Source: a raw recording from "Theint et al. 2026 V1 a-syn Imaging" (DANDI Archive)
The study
Lewy body dementias involve alpha-synuclein aggregates in cortical neurons and impaired visual perception. The authors inject the primary visual cortex (V1) of Thy1-jRGECO1a mice with alpha-synuclein pre-formed fibrils, which seed aggregates, or a control solution, and image the awake mice through a cranial window over the following months.

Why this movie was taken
It is one of many recordings made to compare spontaneous and visually evoked activity. This one is spontaneous activity in front of a black screen, 4 months after injection; the file does not say which injection the mouse received. Two-photon imaging, upper layers of V1, head-fixed. Left panel: jRGECO1a fluorescence, brighter when neurons and their processes fire; it does not report aggregates. Right panel: the same field as rise above each pixel's 30th percentile (dF/F), black 0% to white +70%; faint flickering grain is photon noise. Pixels are 1.1 µm, so each panel is about 410 µm wide. The clip is a 60 s excerpt of a 300 s recording: 150 frames 0.4 s apart, each averaging 4 raw frames, so fast events are blurred. Frames are aligned sideways; motion in depth and bleaching are uncorrected. No stimulus times are given.

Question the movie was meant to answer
Without a patterned visual stimulus, which parts of the field change in brightness, when, how often, and separately or together?

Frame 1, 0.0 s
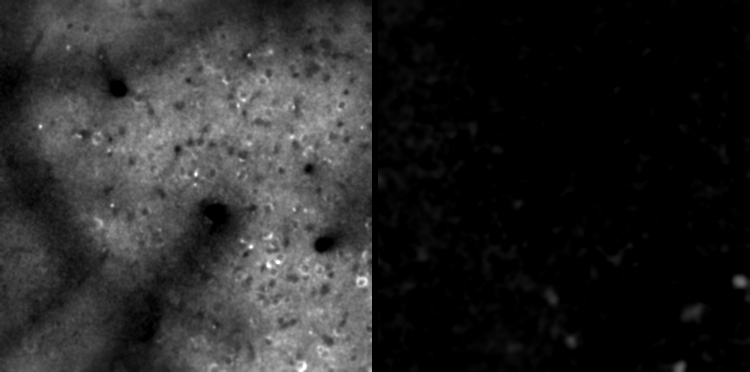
This is upper-layer visual cortex of an awake mouse, where mainly excitatory neurons carry jRGECO1a under the Thy1 promoter. When they fire, calcium enters through voltage-gated channels, binds the sensor and raises its fluorescence; pumps and buffers then clear it over some hundreds of milliseconds, so the signal follows recent spiking rather than single spikes. Labelled somata appear as rings because the sensor is largely kept out of the nucleus. The glow between them is neuropil, the mesh of dendrites and axons. Small dark spots are probably unlabelled or weakly labelled cells, while the larger dark holes are likely vessels plunging through the plane, and the broad dark bands are shadows of vessels nearer the surface.

With only a black screen, any activity should come mostly from recurrent cortical circuits, thalamic input and behavioural state. The recording asks whether cells fire alone or together; alpha-synuclein aggregates could alter that balance, but they are not visible here and this mouse's injection is unknown.

At this moment the network is mostly quiet. The neuropil sits near baseline, and only a few scattered somata are elevated, two of them matching bright labelled cells, suggesting sparse firing or calcium still decaying from earlier spikes.

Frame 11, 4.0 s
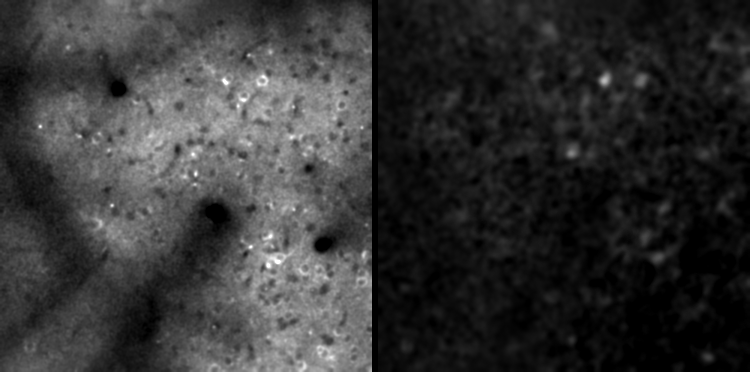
Individual neurons are firing in separate bouts rather than as one population burst. The cell at the right edge that was elevated at the start brightens again at 0.8 s, then fades as calcium is cleared. A site in the upper middle brightens at 0.8 s, nearly subsides, then stays strong from 2.4 to 3.6 s and is partly decayed by 4.0 s. Within that bout the peak moves by about 9 µm, a cell's width, from one spot at 2.4-2.8 s to the other at 3.2-3.6 s, while the vessels stay put. Two touching neurons that fire in turn probably share this site, though a small depth shift could contribute.

Other somata follow their own timing: one beside the left vessel shadow peaks at 2.4 s, and one in the lower-left corner is active from about 2.0 to 3.2 s, then quiet.

Neuropil rises by about 3% at 0.8 s and 6% at 4.0 s, most clearly in the upper field, but is just below baseline at 3.2 s, when the brightest soma is strongly active. That soma therefore fires without broad recruitment. The rises may reflect brief shared input.

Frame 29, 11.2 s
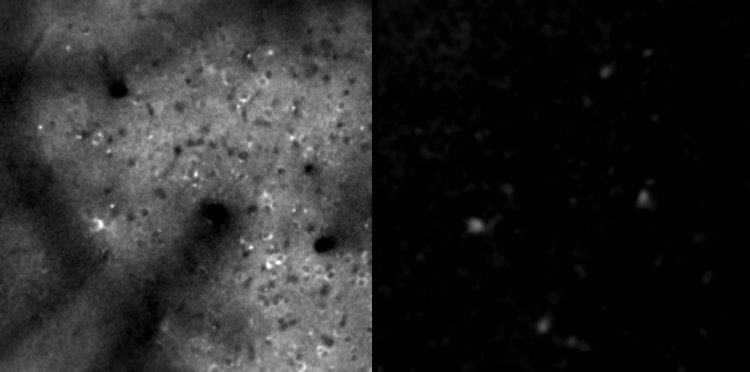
The network shifts from isolated firing to two brief multicellular episodes, then quiets. At 5.2 s more than eight scattered somata are raised together, strongest beside the left vessel shadow, between the two lower vessels and just below the right-hand one. Most have dropped by 5.6 s, a short burst followed by calcium clearance. A second group of similar size peaks at 7.2 s, on top of a neuropil rise of about 9%. The neuron beside the left vessel shadow and the one below the right-hand vessel take part again, joined by upper-field, lower-field and right-edge cells. Shared recurrent input or a change in arousal could recruit such groups, but these frames cannot separate them.

Membership differs between the two: the neuron between the two lower vessels is strong only at 5.2 s, while two upper-field cells active at 5.2 s rise again together at 7.6 s as the rest decline. The neuron beside the left vessel shadow then fires strongly from 10.0 to 10.8 s with few companions and is decaying at 11.2 s; its short proximal processes are bright too.

Neuropil is about 8% above baseline from 9.6 to 10.4 s but slightly below it at 8.8 and 11.2 s. Cell outlines change little as the rise begins, so it is probably activity in many fine processes; some outlines change by 11.2 s, so depth motion may affect weaker somata then.

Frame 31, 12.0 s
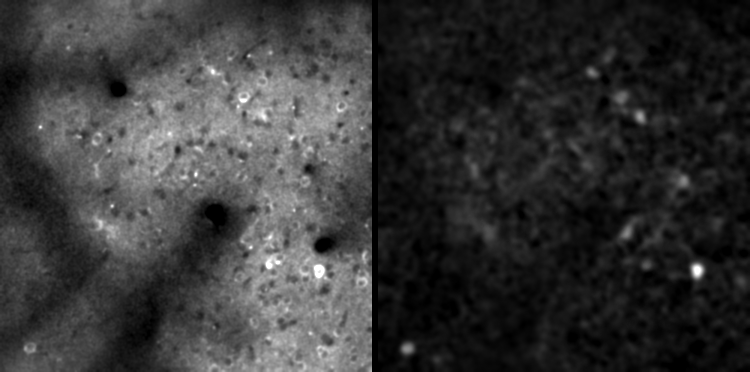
Active membership turns over again. The neuron just below the right-hand lower vessel is near baseline at 11.2 s, clearly raised at 11.6 s and at its strongest at 12.0 s, reaching the top of the dF/F scale. A rise continuing across two frames suggests a burst in which calcium enters faster than it is cleared. This is probably the cell that joined the 5.2 s episode, now firing ahead of most others.

By 12.0 s the lower-left corner neuron is active again and several upper and right-field somata are moderately raised, while the cell beside the left vessel shadow has faded to a diffuse remnant, consistent with continued clearance. The staggered onsets suggest loosely coupled firing rather than one synchronous volley.

Neuropil rises weakly at 12.0 s, perhaps from shared input. Several rings and processes also change sharpness, so depth motion may contribute to this and to the weaker somata, but it poorly explains the isolated, strong rise below the vessel.

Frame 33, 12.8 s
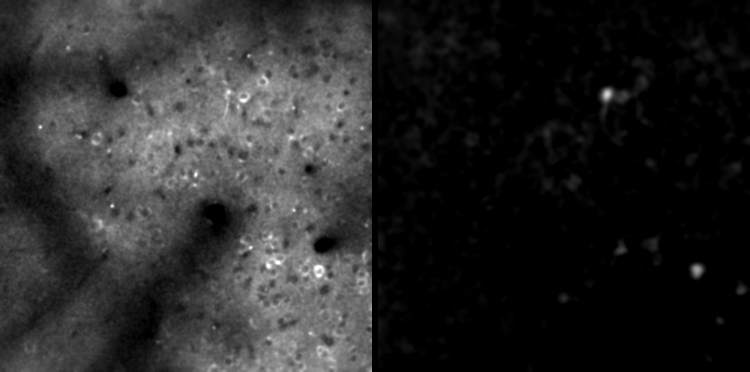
Activity in the upper field passes between two neighbouring structures while most of the network quiets. The ringed soma there goes from moderately raised at 12.0 s to the strongest signal in the field at 12.4 s, probably a short burst, and is only faintly raised by 12.8 s. A smaller spot beside it is already visible at 12.4 s and becomes the brighter one at 12.8 s, with a thin process running from it. Seeing both at once supports two separate structures. This is a different pair from the upper-middle site that was active up to 4.0 s, about 30 µm away. The second structure could be a small soma or a dendrite that fired, or one brought into focus by depth motion: the process also sharpens in the fluorescence image as other cell outlines change.

The neuron below the right-hand vessel falls by 12.4 s but stays raised at 12.8 s, consistent with clearance plus some continued firing. The lower-left corner neuron fades, but its ring nearly disappears too, so defocus probably contributes. Neuropil drops most in the lower field, so the weak rise at 12.0 s was brief.

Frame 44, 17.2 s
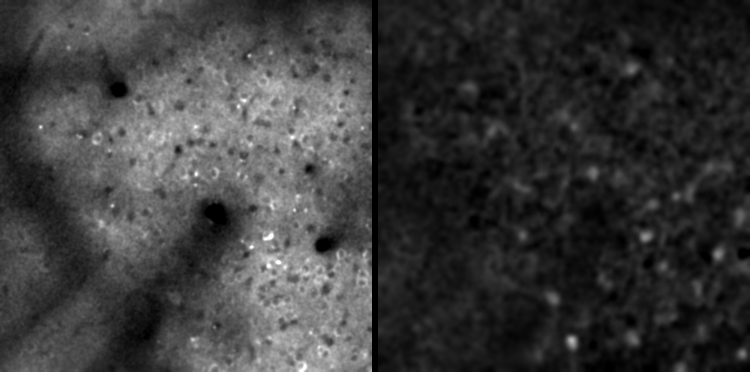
The network returns to brief bouts in single neurons, then falls quiet and recovers as a whole. The lower-left corner neuron is raised at 13.6 s, tops the scale at 14.0 s, is still strong at 14.4 s and is near baseline by 15.2 s, probably a short burst. It peaks together with an upper-field soma and weaker cells on the right. At 15.2 s the lead passes to an upper-field soma, near the vessel at upper left, which has largely faded by 15.6 s. At 13.6 s, elongated mid-field signals look like dendrites or proximal processes, active or drifting into focus.

At 16.0-16.4 s almost the whole field falls below baseline, by 12% at the lowest, somata and neuropil alike. Cell outlines do not change unusually during the fall. Tiny bright points that are probably sensor in lysosomes (PMC4846379, PMC6181368) keep nearly all their brightness. Reduced shared drive to many fine processes is therefore the likelier cause, rather than lost light or movement.

By 17.2 s neuropil is raised by about 8% with many weak somata, perhaps returning input or arousal. This recovery does coincide with a clear depth shift: the ring below the right-hand vessel and several upper rings vanish while others appear. The animal may have moved as drive returned. Which individual somata joined is therefore uncertain.

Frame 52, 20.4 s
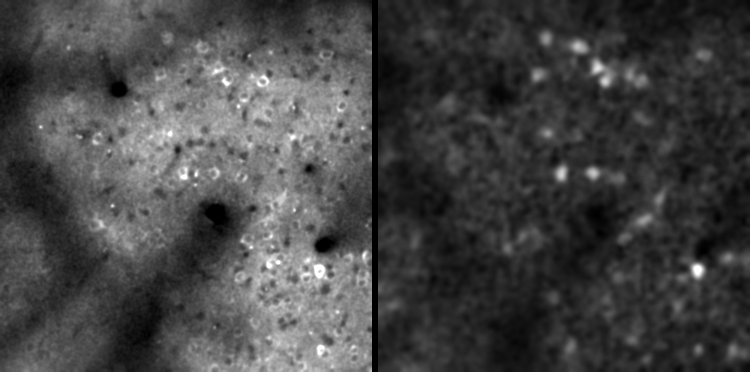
The network goes from a handoff of firing between single neurons to a large episode that includes the surrounding mesh. Three somata in a row above the central vessel act separately. The middle one reaches the top of the scale at 19.2 s and has nearly subsided by 20.0 s, when its neighbour toward the right edge is raised. At 20.4 s the middle cell is up again with the third, while that neighbour fades. Such switching argues against one shared volley, and probably reflects short bursts.

At 20.4 s a group of about six upper-field somata rises together within one 0.4 s step, and the neuron below the right-hand vessel fires strongly again. About eleven of some 58 active sites are raised at once, the most so far. Neuropil climbs with them, from about 3% above baseline at 18.4 s to 8% at 19.6 s and 13% at 20.4 s, its highest so far and spread across the whole field. Many dendrites and axons are therefore engaged, so shared recurrent input or arousal is a plausible recruiter. In other V1 recordings neuropil activity is likewise coherent over at least 200 µm (PMC5519560). Faint rings also emerge among the upper cells, so depth motion may inflate the group somewhat. Elongated mid-right signals may be dendrites, active or drifting into focus.

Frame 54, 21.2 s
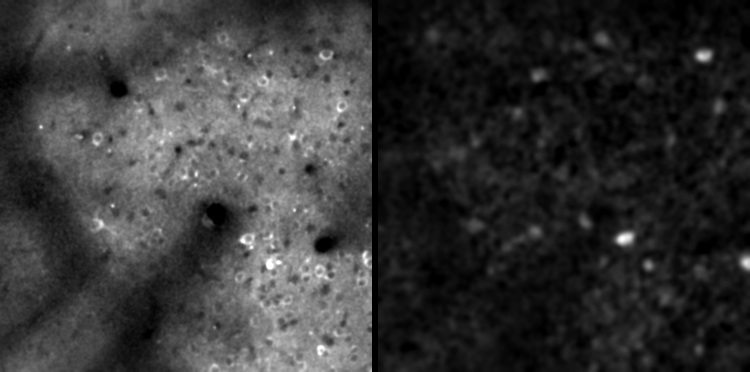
The clustered episode collapses within 0.8 s and firing passes to a few widely spaced neurons. Most of the upper-field group is weaker at 20.8 s and near baseline by 21.2 s. One member instead climbs to the top of the scale at 20.8 s before falling sharply, so even cells raised together peak at different times. The neuron below the right-hand vessel falls by 21.2 s, while a right-edge neuron near it is strongly raised at 20.8 s and stays so. By 21.2 s an upper-right soma and one between the two lower vessels, both weaker at 20.8 s, are strongly raised, probably by fresh bursts.

Neuropil subsides more slowly, from about 13% to 7% above baseline, so the mesh is still engaged as the group disperses. Clearance after brief firing could explain the somatic decline. Some rings above the central vessel and in the upper field fade while others sharpen, but outlines across the field differ no more than usual over this interval, so depth motion is a secondary contributor rather than the main one.

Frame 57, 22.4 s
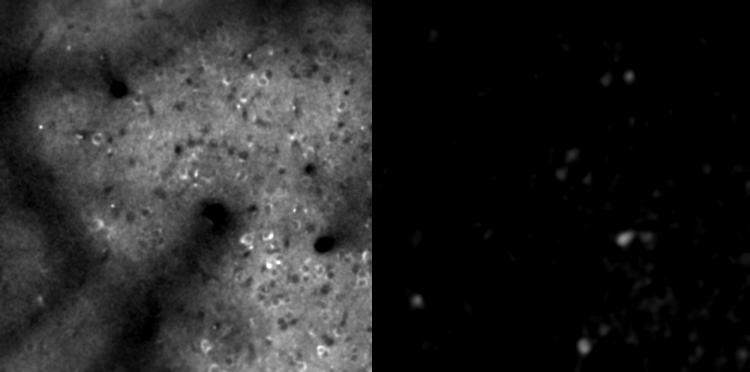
The network's activity winds down into a field-wide low. The upper-right soma and the neuron between the two lower vessels, both strong at 21.2 s, lose about 70% of their signal by 21.6 s, and the second partly recovers by 22.4 s. That loss needs no tissue movement: in Thy1-jRGECO1a mice fluorescence falls by half in roughly 110-180 ms (PMC6181368, anesthetized), so one frame step is enough to clear most of it after firing stops. Upper-right rings fade and the central vessel's outline changes a little, so some depth drift is possible.

Neuropil fades progressively to about 5% below baseline by 22.4 s, less deep than the low at 16.4 s. Cell outlines stay about as similar as usual over these frames, so reduced shared synaptic input is the better explanation.

A few sites still stand out. A cell above the central vessel is raised at 21.6 and 22.0 s, then gives way to weaker spots, while the neuron beside the left vessel shadow brightens modestly at 22.0 s. These may be brief bursts. The signal at the lower border at 22.4 s comes with a newly visible ring, so that soma may simply have entered focus.

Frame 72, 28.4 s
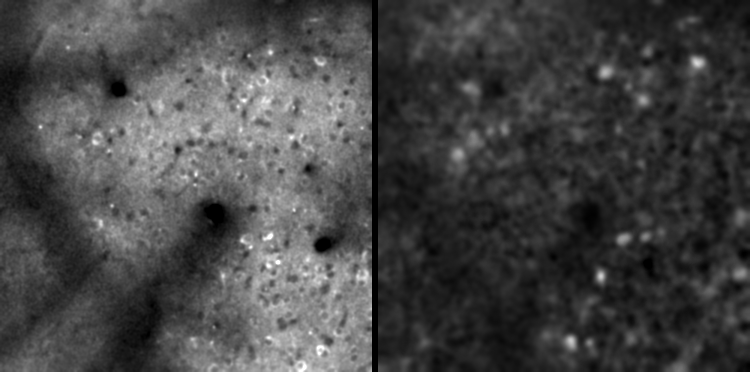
The network moves from scattered single-cell firing to a broad rise that includes the neuropil. Between 23.2 and 26.4 s the active cells keep changing. Two upper-field somata and the neuron between the two lower vessels are raised at 23.2 s; one of those upper cells and a mid-field soma become strong at 23.6 s, and weaker cells follow at 24.4 s. The neuron beside the left vessel shadow, its short processes bright too, peaks at 25.2 s, is lower at 25.6 s and near baseline by 26.0 s. That isolated rise and fall fits a brief burst.

At 27.2 s an upper-field cluster and several lower-right neurons are raised together as neuropil lifts by about 6%. By 28.4 s most of that cluster has faded, yet neuropil is about 14% above baseline and raised nearly everywhere except in the vessels. Shared synaptic input probably drives this; in other V1 recordings neuropil activity is coherent over at least 200 µm (PMC5519560). The last step, from 28.0 to 28.4 s, does come with a depth shift: many rings dim or vanish, another sharpens at upper right and the central vessel's outline becomes rounder. Some of the final increase, and the fading of the cluster, could therefore be refocusing.

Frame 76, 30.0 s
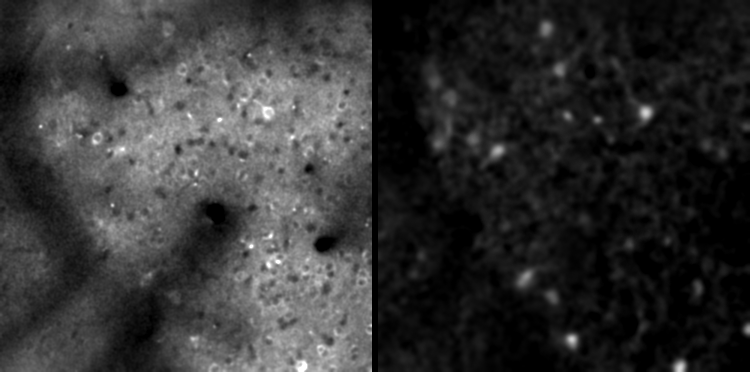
The broad rise subsides within about 1.5 s, while a few neurons keep firing through it. Neuropil stays 11-13% above baseline to 29.2 s, weakens at 29.6 s and is only about 5% above baseline by 30.0 s, lowest at lower right. Two lower-field somata outlast it: one stays raised throughout, and one at the lower border becomes strong at 28.8 s and is only partly down by 30.0 s. Such persistence suggests repeated spiking, not one burst with clearance.

Upper-field cells take turns instead. The upper-right neuron tops the scale at 28.8 s and is near baseline by 29.6 s, as a soma farther left peaks. At 30.0 s another soma rises abruptly with a thin process, probably a dendrite, and two small spots nearby.

The upper-right ring fades from view and other outlines sharpen by 30.0 s, one of the larger changes in outline so far, so depth motion probably affects which somata appear in these frames. The new soma could be both firing and entering focus.

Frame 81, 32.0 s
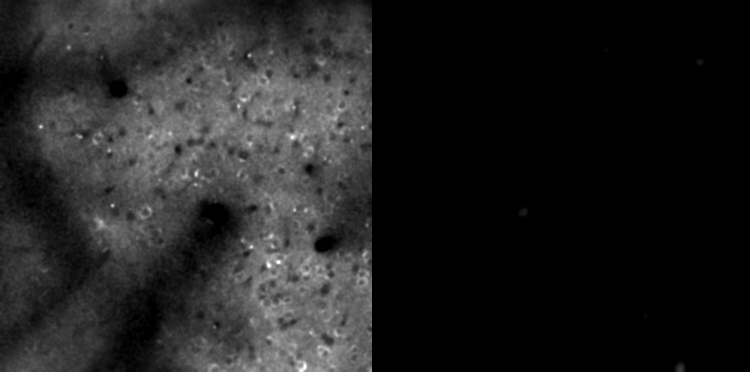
The network goes from brief strong single-cell signals to the deepest field-wide fluorescence low so far, and a lull in shared activity is its likeliest main cause. The upper-field soma that rose at 30.0 s tops the scale at 30.4 s with a process, probably a dendrite, bright beside it, which supports real firing. It loses more than half its signal by 30.8 s, which the sensor's decay in Thy1-jRGECO1a mice can produce in one frame step (PMC6181368), so it need not have left focus. An upper-right neuron then peaks at 30.8-31.2 s as its ring reappears, so firing and refocusing may be mixed there.

Neuropil in the upper-left field rises to about 14% above baseline by 30.8 s, while the lower right barely changes. Nearly the whole field then falls, to 4% below baseline at 31.2 s and 13% below at 32.0 s. The fall is similar in every region. Tiny bright points, probably sensor in lysosomes, do not dim with it, so weaker light or absorption by blood is unlikely. Some rings emerge beside the central vessel and its outline changes slightly, but outlines change no more than usual over the fall. The lower-border soma keeps its ring and is faint at 32.0 s, suggesting lingering calcium.

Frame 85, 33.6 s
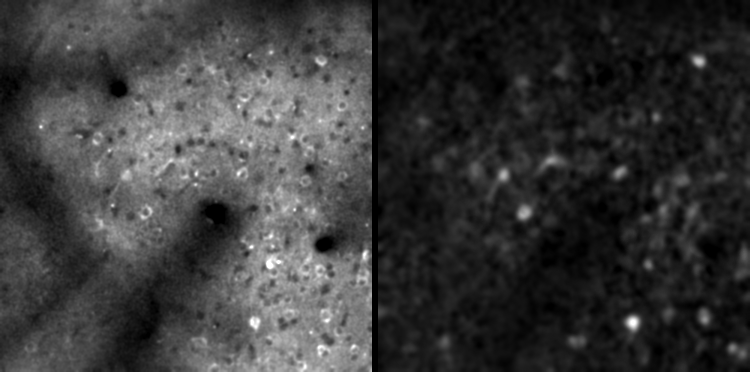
The network comes back from the field-wide low with several firing neurons and a broad neuropil rise. Neuropil recovers first in the right half at 32.4 s, reaches the left by 32.8 s and is about 7% above baseline across the field by 33.6 s. The first step regains about 10% within 0.4 s while cell outlines change no more than usual, so returning synaptic input is a better explanation than tissue settling back into plane.

The soma above and right of the central vessel stays raised from 32.4 s on, and the upper-right neuron climbs to its strongest at 33.6 s, suggesting repeated spiking. Two touching somata left of that vessel swap the lead: one at 32.8 s, both at 33.2 s, the other at 33.6 s. Either alternating bursts or small depth shifts could do this.

At 33.6 s a lower-field soma abruptly tops the scale, probably a burst, while a curved mid-field process and a soma with a thin process appear. These are probably dendrites, but they also emerge in raw fluorescence as the lower-border ring vanishes, so refocusing contributes to this last step.

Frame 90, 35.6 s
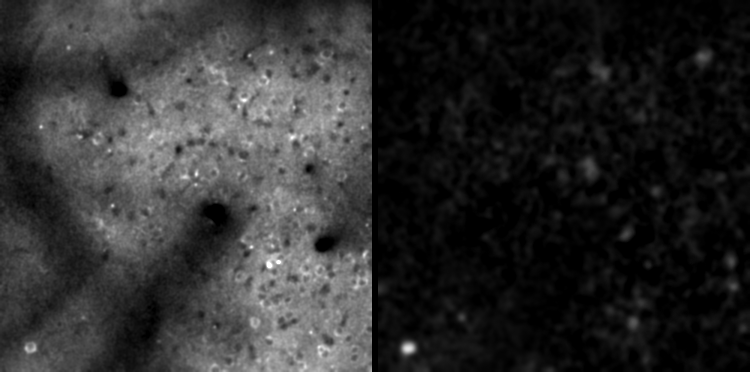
The network runs through overlapping single-cell bouts as a strong neuropil rise subsides. The lower-left corner neuron jumps to the top of the scale by 34.0 s, stays there at 34.4 s, decays through 35.2 s and brightens again at 35.6 s as nearly everything else fades. With its ring visible from 34.0 s on, this suggests a strong burst, clearance, then renewed spiking.

At 34.0 s a soma above the right-hand vessel peaks with a branching process, probably a dendrite, while neuropil stands about 10% above baseline. The process fades by 34.4 s and the soma by 34.8 s. A small soma just below the neuron beside the left vessel shadow rises at 34.0 s, peaks at 34.4 s and fades by 34.8 s; the larger neuron itself stays nearly quiet.

The upper-right and lower-field neurons both dip at 34.4 s, recover at 34.8-35.2 s and drop together by 35.6 s. Outlines across the field change little from 34.0 to 34.4 s, so a shared pause in firing is plausible, though small depth motion cannot be excluded. Neuropil falls to about 2% above baseline by 35.6 s, consistent with less shared input.

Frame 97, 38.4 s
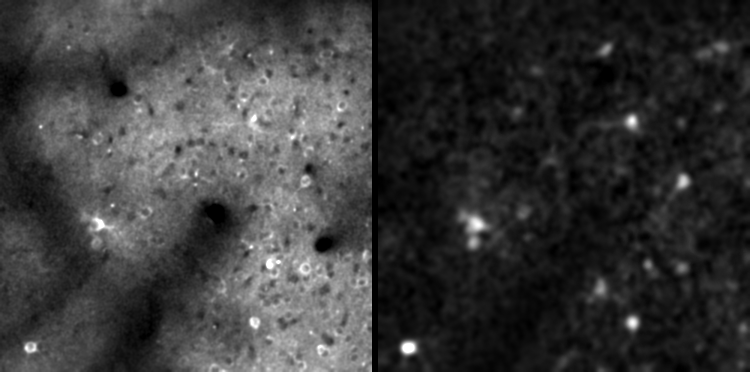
The network passes from a quiet spell into sustained firing by one neuron, then a scattered multicellular rise. At 36.0-36.4 s nearly the whole field is at or just below baseline (about 2%) apart from weak signals, mostly at lower right and in the lower-left corner. This is a lull near baseline, much shallower than the low at 32.0 s.

The neuron beside the left vessel shadow is faintly raised at 36.8 s, jumps nearly to the top of the scale at 37.2 s and stays strong with bright proximal processes to 38.4 s. It leads while neuropil is still at baseline, so this is probably prolonged or repeated spiking without broad recruitment, longer than its earlier bouts. The lower-field soma also climbs from 37.2 s.

At 38.4 s neuropil lifts by about 8% across the field, a cell just below the left neuron joins, and an upper-field soma becomes strong with a thin process, probably a dendrite. The lower-left corner neuron leaps from weak to the top of the scale. Its ring is already visible, though dim, at 37.6-38.0 s, and other outlines change little at this step, so abrupt firing explains the leap better than refocusing. Shared input could recruit these cells together.

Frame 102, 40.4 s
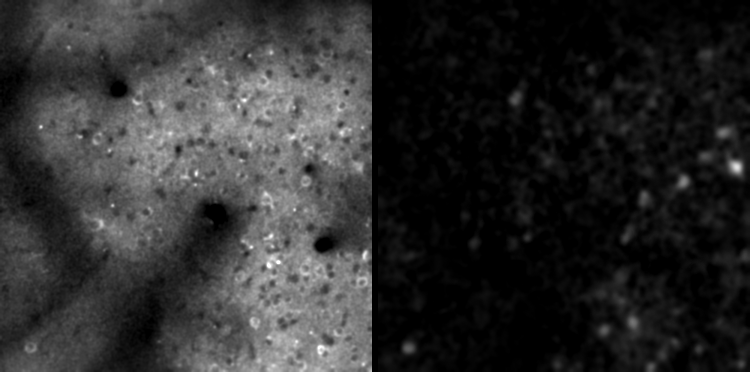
The network relays short bouts among separate neurons, then returns to near baseline. The neuron beside the left vessel shadow stays strong to 38.8 s, when the cell below it peaks; both weaken from 39.2 s, and the upper neuron's processes outlast its soma signal, consistent with the end of a bout of about 2 s. Above the central vessel, branching processes and somata appear at 38.8 s, and one soma leads at 39.2 s but is nearly gone by 39.6 s. A soma near the upper-left vessel then tops the scale at 39.6 s and declines through 40.4 s, a plausible burst followed by clearance. A soma above the right-hand vessel is strong at 38.8 s and again at 39.6-40.0 s.

The lower-left corner neuron falls at 39.2 s, tops the scale again at 39.6 s and falls by 40.0 s. Each fall is to about 60% of the peak in 0.4 s, well within the sensor's clearance rate, and its ring stays visible, so separate bursts suffice.

Neuropil drops first on the left by 40.0 s and settles within a few percent of baseline at 40.4 s, slightly higher on the right. Cell outlines are unusually stable meanwhile, so this probably reflects less shared input rather than a tilt or depth shift. As it settles, a right-edge soma strengthens to lead at 40.4 s, probably from fresh spiking.

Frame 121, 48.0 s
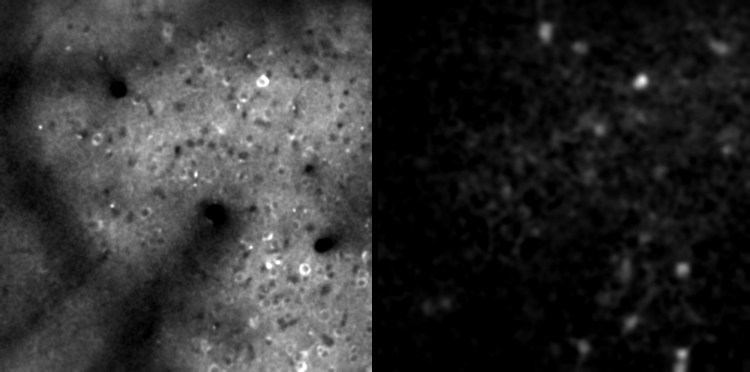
The network moves from overlapping bouts through two near-blank lows to firing by a new set of cells. The lower-left corner neuron holds the strongest long bout so far: it reaches the top of the scale by 41.6-42.0 s, stays near it to 43.2 s and decays through 44.0 s. Its ring is visible throughout, so this is probably sustained or repeated spiking for about 2 s. Meanwhile the right-edge lead has passed to a soma just above, and a mid-right soma shows a thin process, probably a dendrite.

At 43.6-44.0 s nearly everything sits about 5% below baseline except one mid-field soma and weak remnants. Cell outlines are almost unchanged since 42.8 s, so displacement does not explain this low; reduced shared input is likelier.

Neuropil recovers to about 5% above baseline at 45.6 s with scattered upper-right somata, then drops within 0.4 s to 7% below at 46.0 s with no change of plane. A clear depth shift follows by 46.4 s, and the corner ring fades. Lower-border somata are strong at 46.8 s, and an upper-field ring nears the top of the scale at 48.0 s, probably in a burst. The raised soma below the right-hand vessel at 48.0 s lies about a cell's width from the one at 45.6 s, so two neighbours may alternate, though refocusing after the shift could do the same.

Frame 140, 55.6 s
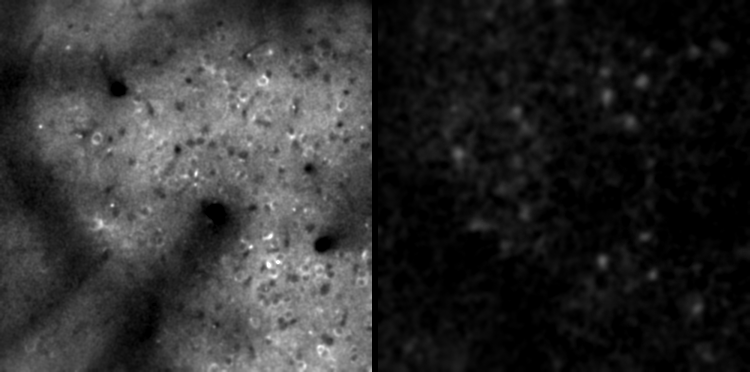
The network alternates between field-wide lows and weak neuropil rises, with brief strong signals from single neurons and one small cluster. The cells leading at 48.0 s are almost gone by 49.2 s, including the upper-field soma; its ring fades too, so refocusing may add to calcium clearance. At 50.0 s neuropil is about 6% below baseline. At 50.4 s it is still low while two somata near the lower border are raised, so at least these cells probably fire without broad recruitment.

At 52.0 s neuropil is only about 2% above baseline, and a soma above and left of the central vessel tops the scale, probably in a burst. At 52.4 s it stays strong as two or three neighbours toward the upper-left vessel join it, a local group that is gone by 52.8 s. Outlines change somewhat as it disappears, so refocusing may sharpen its end. At 53.2 s the field is about 4% below baseline except for two strong right-edge somata, which firing, focus or a sideways shift at the border could explain.

Neuropil is raised by 4-6% at 54.0-54.8 s with little somatic activity. At 55.2 s an upper-field soma and the neuron beside the left vessel shadow are raised. By 55.6 s neuropil has receded on the right, while scattered somata, including a 48.0 s upper-field cell with its ring visible again, are modestly raised. Shared input could pace these swings.

